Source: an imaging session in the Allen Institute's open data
# The neuron that fired after the drink

A thirsty mouse could earn water by activating one neuron in its motor cortex. The neuron was capable of large, sustained bursts, and they came most readily just after a drink, when they earned nothing. It fell quiet while the mouse drank, often came alive a second or so after the last lick, and sometimes stayed active long enough to hold up the next trial.

The mouse's success rate nearly doubled during the session, which looks like learning. But the task had been made easier partway through, and that accounts for the gain. The session therefore shows a neuron that reward did not measurably retrain in 27 minutes. It and its neighbours followed a cycle of starting a trial, drinking and stopping, and the chosen neuron was most active in a part of that cycle that the task did not pay for.

## The circuit and the task

Layer 2/3 of primary motor cortex combines input from sensory cortex, frontal cortex and thalamus, and excites the deeper neurons that send commands to the brainstem and spinal cord. Here, 21 hand-picked cells were followed 125 µm below the surface, near the top of that layer, in a seven-month-old female mouse. Her excitatory neurons carried the calcium indicator GCaMP6s and were imaged about 19 times a second. Activity is given as ΔF/F, the fractional rise in fluorescence above a cell's resting level, so 0.5 means 50% brighter. Each cell's signal includes some glow from the surrounding tissue.

One cell, the conditioned neuron, controlled a motorised water spout. Each trial began with the spout withdrawing and a tone sounding. Whenever the neuron's fluorescence exceeded a threshold, the spout stepped towards the mouth, faster for brighter signals. Eleven steps, or 6 mm, within 10 seconds made a hit, and a lick then released water. The spout also crept forward by itself, so up to five of the steps came free. The next trial could not start until the neuron was quiet.

The mouse scored 44 hits in 103 trials. The rig also scheduled a pulse of blue light after every trial, for a purpose that is not recorded. How much training this mouse had already received is unknown.

In published work on this task, conditioned neurons on average double their response within 40 trials while most neighbours change little, although individual sessions vary widely (Daie et al., 2026, bioRxiv preprint).

## The conditioned neuron fell quiet for the drink and burst afterwards

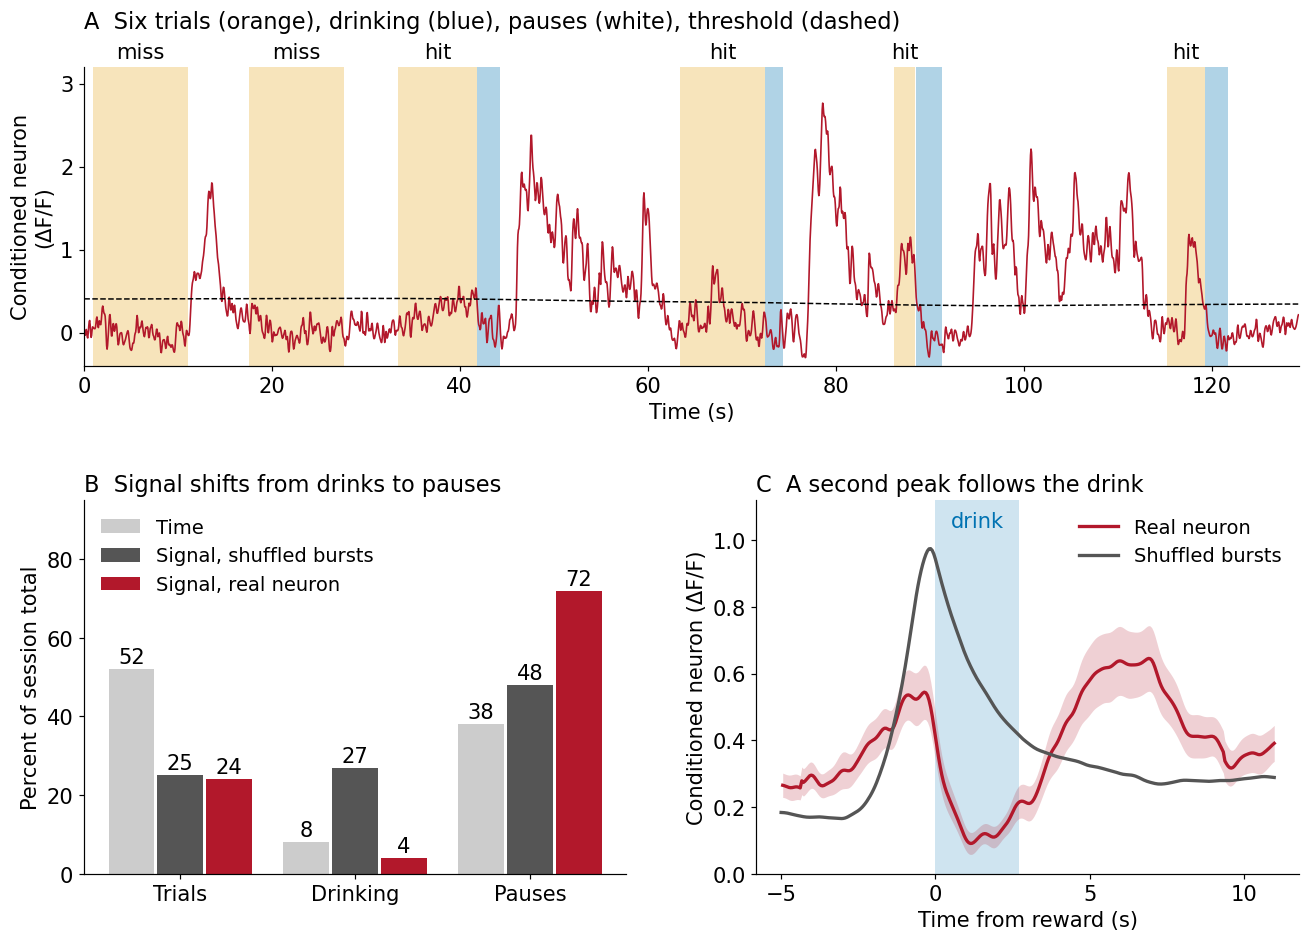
*The conditioned neuron in the most striking stretch of the session (A), its above-threshold signal over the whole session (B), and its average around all 44 rewards, with standard error (C). Dark grey shows what the task's rules produce from the same bursts in shuffled order.*

Trials filled 52% of the session but received only 24% of the neuron's above-threshold signal. That shortfall comes from the rules, because a trial starts only when the neuron is quiet and ends soon after it becomes active. The same bursts, shuffled in time and run through the same rules, give trials 25%.

What belonged to the neuron was where the rest went. Shuffled bursts spill over into the drink, which collects 27% of their signal, but the real cell put only 4% there. The pauses, from the last lick or the end of a failed trial to the next start, received 72% instead of the expected 48%.

The excess came after rewards. The neuron averaged 0.50 in the 1.5 seconds before water arrived, as it pulled the spout in. It dropped to 0.11 late in the drink, then climbed to 0.56 between 1 and 3.5 seconds after the last lick. That is twice its session mean of 0.27 and well above the 0.33 expected from shuffled bursts (p < 0.01), although the second peak was uneven and exceeded the mean after only 28 of the 44 drinks. After misses the cell merely returned to its average, at 0.26. When quiet, it began about 15 bursts a minute in the three seconds after a drink, against 5 after a miss and 3.5 during trials.

Daie and colleagues describe conditioned neurons whose activity remains raised after reward and delays the next trial. In this cell the late activity was a separate episode, following an interval of near silence. Waiting for it to settle cost 2.6 seconds on average after a hit, 0.8 seconds after a miss, and once 19 seconds.

The bursts did not need a drink. In four minutes recorded just before the task, with no logged trials or water, the cell produced equally large peaks, and more often (5.6 a minute against 3.2). It may be driven by something the mouse does when idle, which drinking interrupts and the end of drinking prompts. The published selection rule favours cells that are active but respond weakly to trial start, and could easily pick a cell of this kind.

## Success rose, but the neuron did not improve

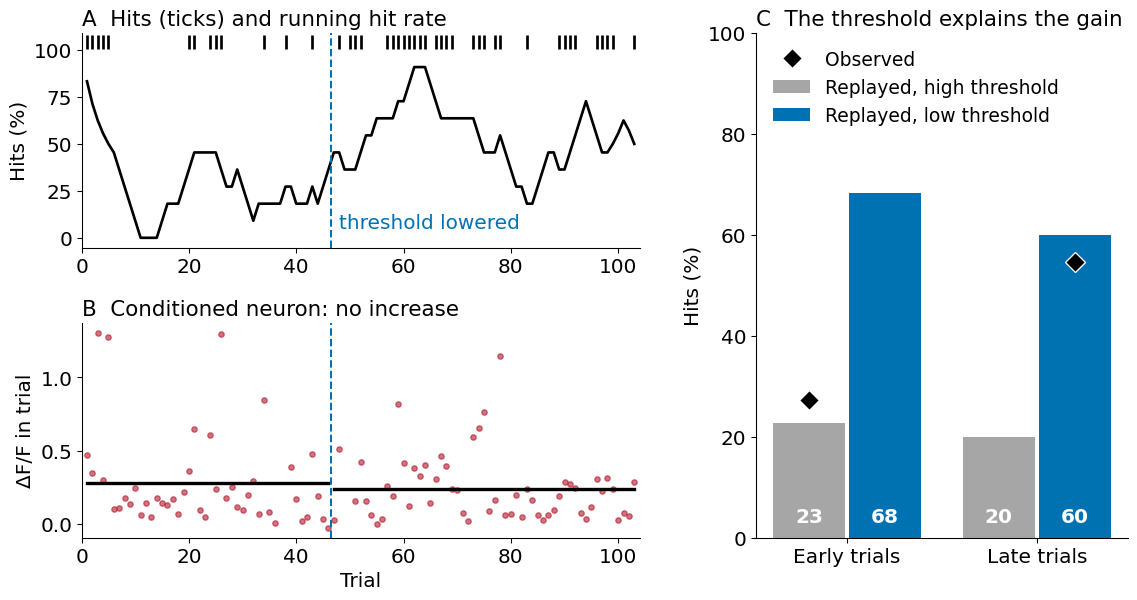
*Hits (A) and the conditioned neuron's activity (B) across trials. Panel C shows what the recorded activity would have earned under each threshold.*

The mouse hit the first five trials and then missed fourteen in a row. At trial 47 the threshold was lowered, from about 63% above the cell's resting brightness to about 41%. Hits rose from 13 of 46 trials (28%) to 31 of 57 (54%).

The neuron's activity during trials did not rise. It averaged 0.28 per trial before the change and 0.24 afterwards, with no trend over the session (rank correlation −0.11, p = 0.30) or over the first 40 trials. Its peak after drinking did not grow reliably either, going from 0.48 to 0.59 (p = 0.50).

The cell's recorded activity can be replayed through a model of the spout, which reproduces the real outcome on 94 of 99 usable trials. Under the easier threshold, its early activity would already have won 68% of trials, compared with 60% for its late activity. Under the harder threshold the figures are 23% and 20%, though the last is an underestimate because real rewards cut those trials short. The cell's resting brightness faded by about 7%. Allowing for this lifts the 60% to a little over 70%, still not reliably better than the early trials.

The neuron's timing gave the mouse no clear advantage either. Its activity won 43% of replayed trials at the true start times. It would have won 50% at random start times, and 39–47% at random moments when it had just been quiet. Many hits were probably the product of ordinary fluctuations, measurement noise and the spout's own creep. The cell brightened slightly at trial start, by 0.09, but it rose almost as much after any quiet spell.

## Drinking quietened twelve cells and recruited five

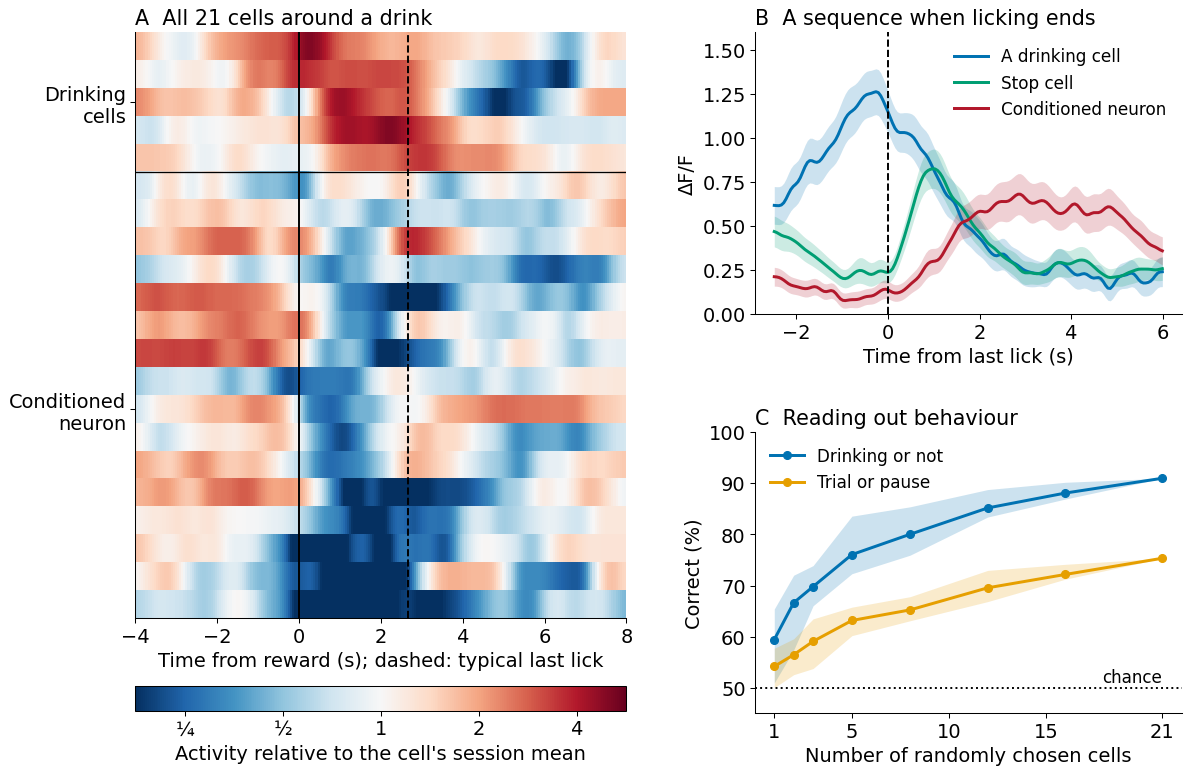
*Activity of every cell around reward, corrected for the indicator's slow decay (A); three cells around the last lick (B); and how well groups of cells reveal behaviour (C).*

Drinking changed which cells were active. The mouse licked at about 7.5 per second, for a median of 2.7 seconds after each reward. Over the first two seconds, 12 of the 21 cells were suppressed, typically to 31% of their activity in the rest of the session. The conditioned neuron was one of them, at 33%. Five cells became 2.3 to 4.6 times more active, and four showed no reliable change. All 17 affected cells moved in the same direction on odd and even rewards.

The gains and losses nearly cancelled. Summed over the 21 cells, activity during drinking was 108% of its usual level, so a signal pooled across them would have concealed most of the change.

The five drinking cells peaked at different times: two at 0.6 seconds after reward and the others at 1.4, 2.4 and 3.4 seconds, the last after licking had usually ended. They also differed in what they needed. The mouse sometimes licked the spout before it would release water, for about half a minute in total. Three drinking cells were active during those dry licks, at about three or more times their usual level, and so seem to follow licking or its accompanying movements. Another was nearly four times more active during drinking but stayed well below its usual level during dry licking. It was no simple water detector, since it also rose from 0.04 to 0.39 at trial start, without water or licks. The conditioned neuron was quiet during dry licks too.

The brain shifted by one or two micrometres around each reward, but this displacement, measured about once a second, does not explain the suppression. Compared with non-drinking moments of matching displacement, the twelve cells were still down to a median of 25%. The two earliest drinking cells did lose their excess in this comparison. For them, licking and brain displacement cannot be separated.

Excitatory cells in cortex are known to inhibit one another through shared interneurons, so the drinking cells may help to silence the rest. Alternatively, the mouse may hold its body still to drink, removing the input that drives the other cells.

## A "stop cell" marked the last lick

The end of drinking was an event in its own right. Four of the five drinking cells faded, and six cells brightened within 1.5 seconds of the last lick. Only two of the six rose far above their usual level in that time; the others were mostly recovering from suppression.

The clearest was a "stop cell", which rose from 0.23 to 0.83, reaching half its rise in 0.5 seconds and peaking at 1.0 second. This cell also responded at trial start, so it may mark transitions more generally. On average the conditioned neuron followed, reaching half its rise at 1.3 seconds and peaking at 2.8 seconds.

The blue light was an obvious rival cause, because it was scheduled 2.2 seconds after each reward, close to the usual end of licking. But drinks lasted anywhere from 1.4 to 6.0 seconds, and the stop cell moved with them. Its onset came 0.9 seconds later for each extra second of licking (95% interval 0.4–1.3). Nor did the light excite it after misses.

The conditioned neuron was more loosely tied to the last lick. Its average rise came 3.6 seconds after reward for the shortest third of drinks and 5.1 seconds for the longest third, and it lined up with true last licks better than with shuffled ones (p < 0.01). On single trials, however, its onset was too scattered to track drink length (rank correlation 0.13), so a contribution from the light cannot be excluded.

A delay of more than a second is long for a membrane simply rebounding from inhibition. My guess is that the sequence reflects a chain of actions, such as closing the mouth, shifting posture and resettling the paws. No video was available to test this.

## The response to trial start was nearly three times larger after a hit

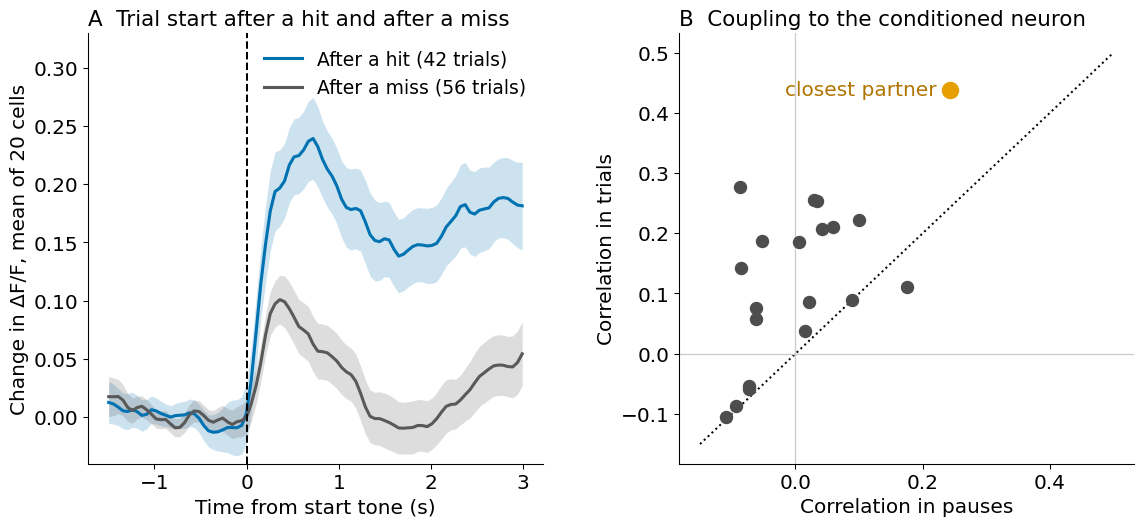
*The response of the 20 other cells to trial start (A), and each one's correlation with the conditioned neuron in trials and in pauses (B). The dotted line marks equality.*

Ten of the conditioned neuron's 20 neighbours were excited in the first second of a trial, and none was reliably suppressed. The response depended on what had just happened. The neighbours rose by 0.18 on average after a hit and by 0.06 after a miss (p < 0.001), from the same starting level. Sixteen leaned this way, but four supplied two thirds of the difference. It held when the new trial was itself a miss (0.15 against 0.05), so it was not just a by-product of succeeding again. In the conditioned neuron the difference was not reliable (p = 0.37).

Behaviour ran in matching streaks. A hit followed 65% of hits but only 25% of misses, more clustering than the threshold change can explain (p < 0.001). Once 25 seconds had passed without water, four neighbours were less active and three were more active, by 1.6 to 2.1 times. Within failed trials alone, only two of these differences remained reliable, both of them decreases. The larger was a fall from 1.07 to 0.30.

These cells may register engagement, with a reward leaving the mouse readier to move at the next start. Performance states in other mouse tasks are known to track arousal and uninstructed movement (Hulsey et al., 2024, Cell Reports). There is also a sensory explanation, since after a hit the spout withdraws from right beside the mouth. Among misses the response did not grow with the distance withdrawn (rank correlation 0.04). Still, only hits brought the spout all the way in, so reward history and touch remain entangled.

## The neuron was weakly coupled to its neighbours in trials, and hardly at all in pauses

During trials the conditioned neuron was positively correlated with 11 of its 20 neighbours, and in pauses with only one. The median correlation fell from 0.13 to 0.01, and 18 of the 20 pairs had lower values in pauses. With brain motion and the shared time course of each period discounted, the contrast was smaller but persisted, at ten partners against three. The coupling was lowest in pauses after a drink (−0.06, against 0.05 after a miss), and was near zero with the blue light on or off.

One cell was its closest partner in both settings, with correlations of 0.44 and 0.24. The two were distinct cells. They shared no frame-to-frame noise, and the partner had the opposite overall preference, being more than twice as active in trials as in pauses.

One reading is that there are two routes to the same neuron. In trials it would be carried along by a broad input that reaches many cells, while after a drink an input that misses most of these neighbours drives it harder. Any such separation is incomplete, because the neighbours' coupling strengths followed a similar order in the two settings (correlation 0.62). Feedback could also contribute, since only in trials did the neuron's bursts move the spout, although no cell responded reliably to isolated spout steps.

## A dozen cells were enough to reveal drinking

On held-out half-second stretches, a randomly chosen cell distinguished drinking from other behaviour with 59% accuracy, where chance is 50%. Five cells reached 76%, twelve reached 85% and all 21 reached 91%. The information was unevenly spread: the best single cell scored 84%. The 16 cells that drinking did not excite still reached 78% together, so suppression was itself informative.

Brain motion alone identified drinking with 87% accuracy, and the cells fell to 78% once everything shared with that motion was removed. Because the brain moves whenever the mouse licks, the shared part could be either real movement-related activity or an imaging artefact.

Trials were harder to tell from pauses, at 75% with all 21 cells and 69% from brain motion alone. The conditioned neuron by itself reached 65%, helped by rules that keep its bursts out of trials. The coming outcome was only weakly foreshadowed. Before the tone, the neighbours ranked a future hit above a future miss 66% of the time, less well than the previous outcome and the threshold setting together did (74%).

## Why did the neuron not learn?

One session cannot say, and sessions without improvement also occur in the published work. This one offers two candidates. The first is a poor match between cell and task. The neuron had little or no response to trial start and burst most readily after the reward, while the free steps and lowered threshold let chance fluctuations earn water. Long runs of misses may have given the circuit few occasions to link activity with success.

The second is the blue light. Its pulses typically lasted 2.5 seconds and were adjusted to occupy a steady sixth of the session. They had little immediate effect. After misses, fluorescence across the cells dipped by about 3% at light onset, one cell responded on a minority of trials, and no cell was reliably excited when the light ended. A similar schedule, with light on for a fifth of the time, has been used to operate a light-sensitive blocker of the plasticity enzyme CaMKII (Widmer et al., 2022, eLife). This mouse had received brain injections, but their contents are not listed. That plasticity was deliberately being blocked is only a guess, and there were no light-free trials for comparison. The session should not be taken as evidence that an untreated motor cortex cannot learn to use such a cell.

What the session does show is that this neuron, though wired to a reward, kept its place in the surrounding circuit's routine. That routine quietened it during drinking and often drove it hardest just afterwards.

